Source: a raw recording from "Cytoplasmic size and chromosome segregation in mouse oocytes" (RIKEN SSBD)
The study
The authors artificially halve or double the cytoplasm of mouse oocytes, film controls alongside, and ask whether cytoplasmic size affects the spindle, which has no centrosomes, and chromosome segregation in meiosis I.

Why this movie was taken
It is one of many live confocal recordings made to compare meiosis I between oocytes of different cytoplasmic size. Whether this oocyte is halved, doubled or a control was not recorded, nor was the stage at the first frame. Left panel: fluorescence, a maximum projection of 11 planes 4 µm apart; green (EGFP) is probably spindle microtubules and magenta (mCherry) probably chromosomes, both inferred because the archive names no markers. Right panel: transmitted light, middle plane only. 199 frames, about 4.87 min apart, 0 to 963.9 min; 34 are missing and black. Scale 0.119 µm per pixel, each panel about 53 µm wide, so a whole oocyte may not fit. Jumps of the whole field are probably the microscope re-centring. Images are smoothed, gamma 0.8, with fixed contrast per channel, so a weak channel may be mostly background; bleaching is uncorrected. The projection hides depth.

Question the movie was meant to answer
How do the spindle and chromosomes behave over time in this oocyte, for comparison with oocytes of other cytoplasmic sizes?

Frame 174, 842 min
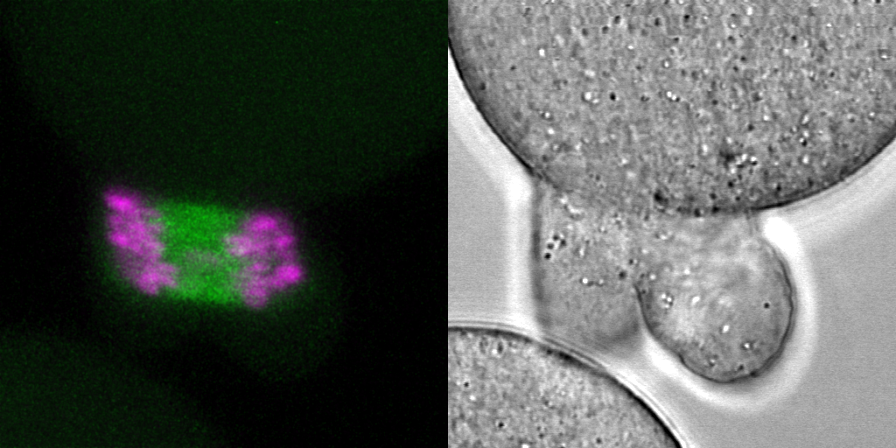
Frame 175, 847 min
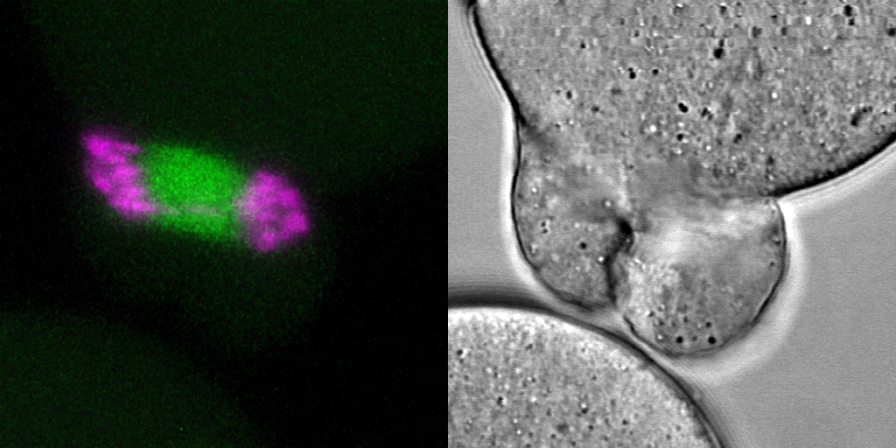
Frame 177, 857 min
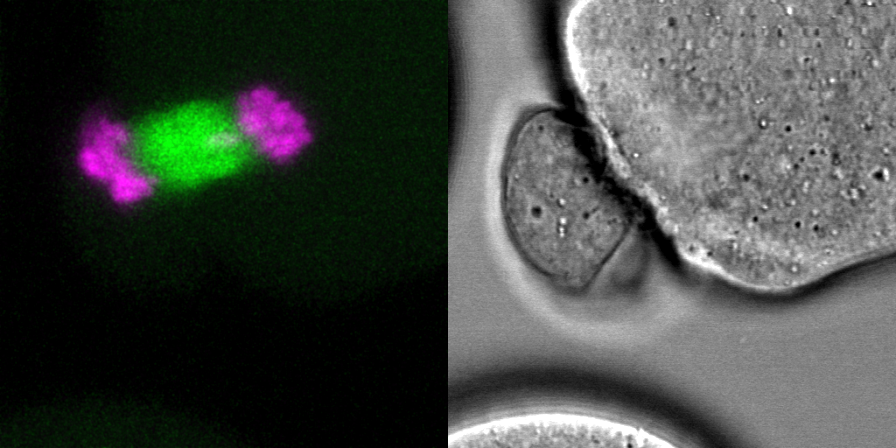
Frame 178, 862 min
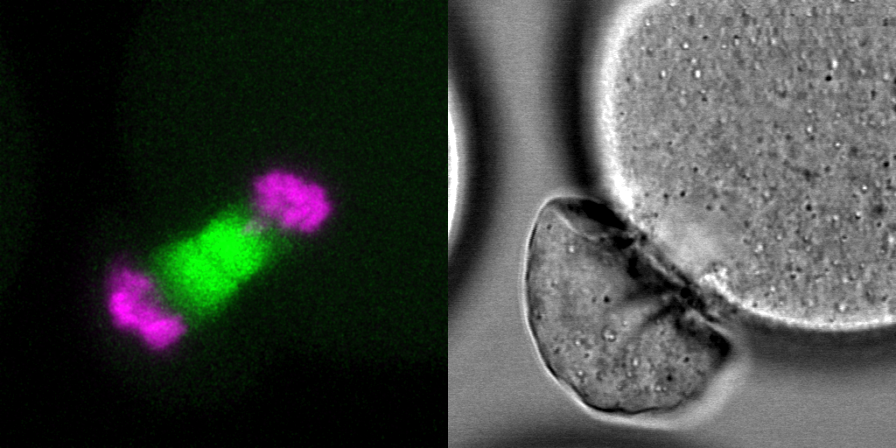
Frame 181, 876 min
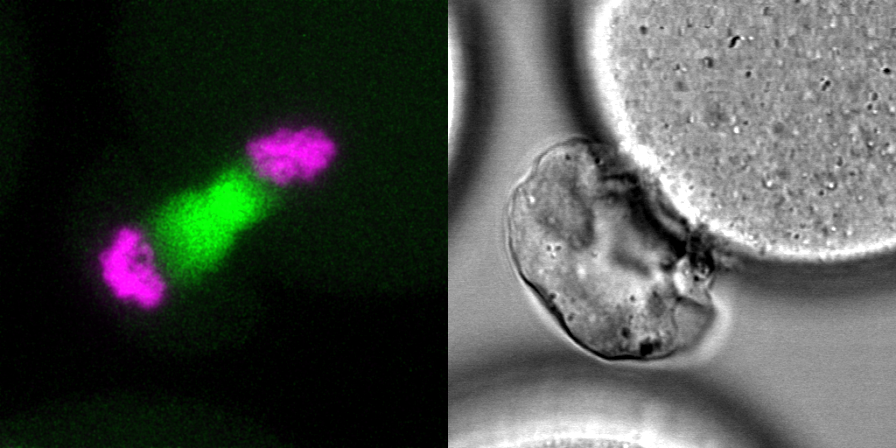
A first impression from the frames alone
Late-resolving chromatin stretches across the midzone and joins the oocyte set. Seen: chromatin signal persists between the sets at 842 min, becomes a thin line along the midzone at 847 min, an elongated body near the oocyte set at 852-857 min and a patch beside that set at 862 min. A tail projects from the same set at 881-886 min. Inference: a late-separating homologue pair, a merotelic chromosome or stretched arms. The tail may be the same material. It matters because the plate looked orderly after a long metaphase, so length of arrest and alignment did not ensure clean separation.

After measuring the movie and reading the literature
One late chromosome stretches before joining the egg
In one mouse egg cell's first division, roughly one chromosome's worth of DNA lagged, stretched, between the two separating groups, and joined the group kept by the egg within about 35 minutes, a kind of lag already known in mouse eggs.

What could not be tested comes first: no kinetochore marker, no depth data and no final chromosome count exist here, so the cause is open. The one further test available, whether the thread is continuous, was ambiguous.

Seen, in 1 of 5 anaphases examined: the homologues began to part between 828 and 833 min, and some chromatin stayed between the groups. At 838-842 min there was more than one faint connection. At 847 min a tail on the polar-body group and an elongated body lay nearly end to end along the midzone. By 852 min a clear gap separated the body from the polar-body group, by 862 min it was a stub on the oocyte group, and by 867 min it had merged. The first reader's description holds, except that the tail at 881-886 min cannot be tied to this body, since no projection is seen at 867 and 876 min.

The signal is not an artefact of bleed-through or saturation. Mid-gap brightness was 35% of the groups' at 18.3 µm separation and fell to 2-3% while the green midzone brightened to its display limit. Projection could not create the body, but could make a tail and a body at different depths look joined. Indeed the junction dips and steps sideways by 0.7 µm, and the oocyte-side link is close to halo level. Frames 4.87 min apart also hide the moment of release.

The body carries 5-7% of one group's projected signal, and 0.6-1.0 of a neighbouring egg's chromosome or 1.0-1.7 of a half bivalent in the same oocyte earlier. Roughly one chromosome is fair; exactly one is not shown.

Inferred: a homologue pair that separated late (about 45%). A merotelic chromosome (30%) or ordinary trailing arms (22%) remain plausible. Arrival in the oocyte group does not show aneuploidy, and segregation may have been correct.

Four other anaphases in three movies showed no such body, although overlap and missing frames weaken two of these comparisons. Nothing can be said about cytoplasmic size. The plate was compact before onset (spread 1.75 by 3.38 µm), so in this one cell alignment did not ensure prompt separation.

That is known. The nearest paper opened reports anaphase I lagging in 15.1% of young-adult and 92.2% of juvenile mouse oocytes, and most meiosis II laggards also came from normally placed chromosomes. The source paper could not be opened; its abstract concerns misaligned chromosomes at anaphase entry. What remains is one clear example of a known kind of lag.

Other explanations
(a) Merotelic single homologue, pulled to both poles and ending at the oocyte pole: about 30%. For: stretched body, late arrival. Against: does not by itself explain the opposing tail. Test needed: kinetochore marker; cannot be run.
(b) Ordinary trailing arms of correctly segregating homologues, no attachment or linkage error: about 22%. For: several early connections; the tail and body do not line up exactly; arms project in another movie. Against: a body 5-6 µm long with roughly a chromosome's signal, and no equivalent in 4 other anaphases.
(c) Out-of-focus overlay or bleed-through: about 3%. Against: narrow, sharp body; dark red in a brighter midzone later. The projection cannot show whether tail and body lie at the same depth.

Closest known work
PMC13192740 (preprint, opened): nearest. Live imaging of mouse oocytes; anaphase I lagging in 92.2% of juvenile and 15.1% of young-adult oocytes, attributed to excess cohesion. Same: lag in anaphase I, mouse oocyte. Differs: age comparison with cohesin tests; here one oocyte of unknown size and donor age, no cohesin or kinetochore marker. Nothing is left as new except this single time course.
PMC4507009 (opened): kinetochore tracking of mouse meiosis I; 0/167 young and 20/275 aged oocytes missegregate, mostly after bivalent hyperstretching before anaphase. Differs: here the stretch follows onset.
PMC6680117 (opened): mouse anaphase II; 9 of 13 laggard-producing chromosomes sat among normal ones at the plate. Same: an aligned plate does not exclude a laggard. Differs: meiosis II.
PMC4755749 (opened): human meiosis I, merotelic attachment and lagging. Differs: human.
PMC12457643 and PMC7253481 (opened): same laboratory, EGFP-Map4 / H2B-mCherry; no matching event in the passages read.
PMC12800424 (opened): cell size and lagging in mouse embryos, not oocytes.

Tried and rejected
Bleed-through of the bright midzone into red: rejected. Saturation: absent at 838-847 min. A thread proven continuous from set to set: not supported; this claim was withdrawn. Tail at 881-886 min as the same body: not supported. Set totals to find which set gained a chromosome: rejected, because the projection compresses them by an unknown amount. Counting chromosomes in egg and polar body: impossible, the egg set leaves the field. An automatic outlier score also flagged frames 179 and 181-185, where it picks up haloes and arms of the sets; it does not separate bridge from no bridge and was not used.

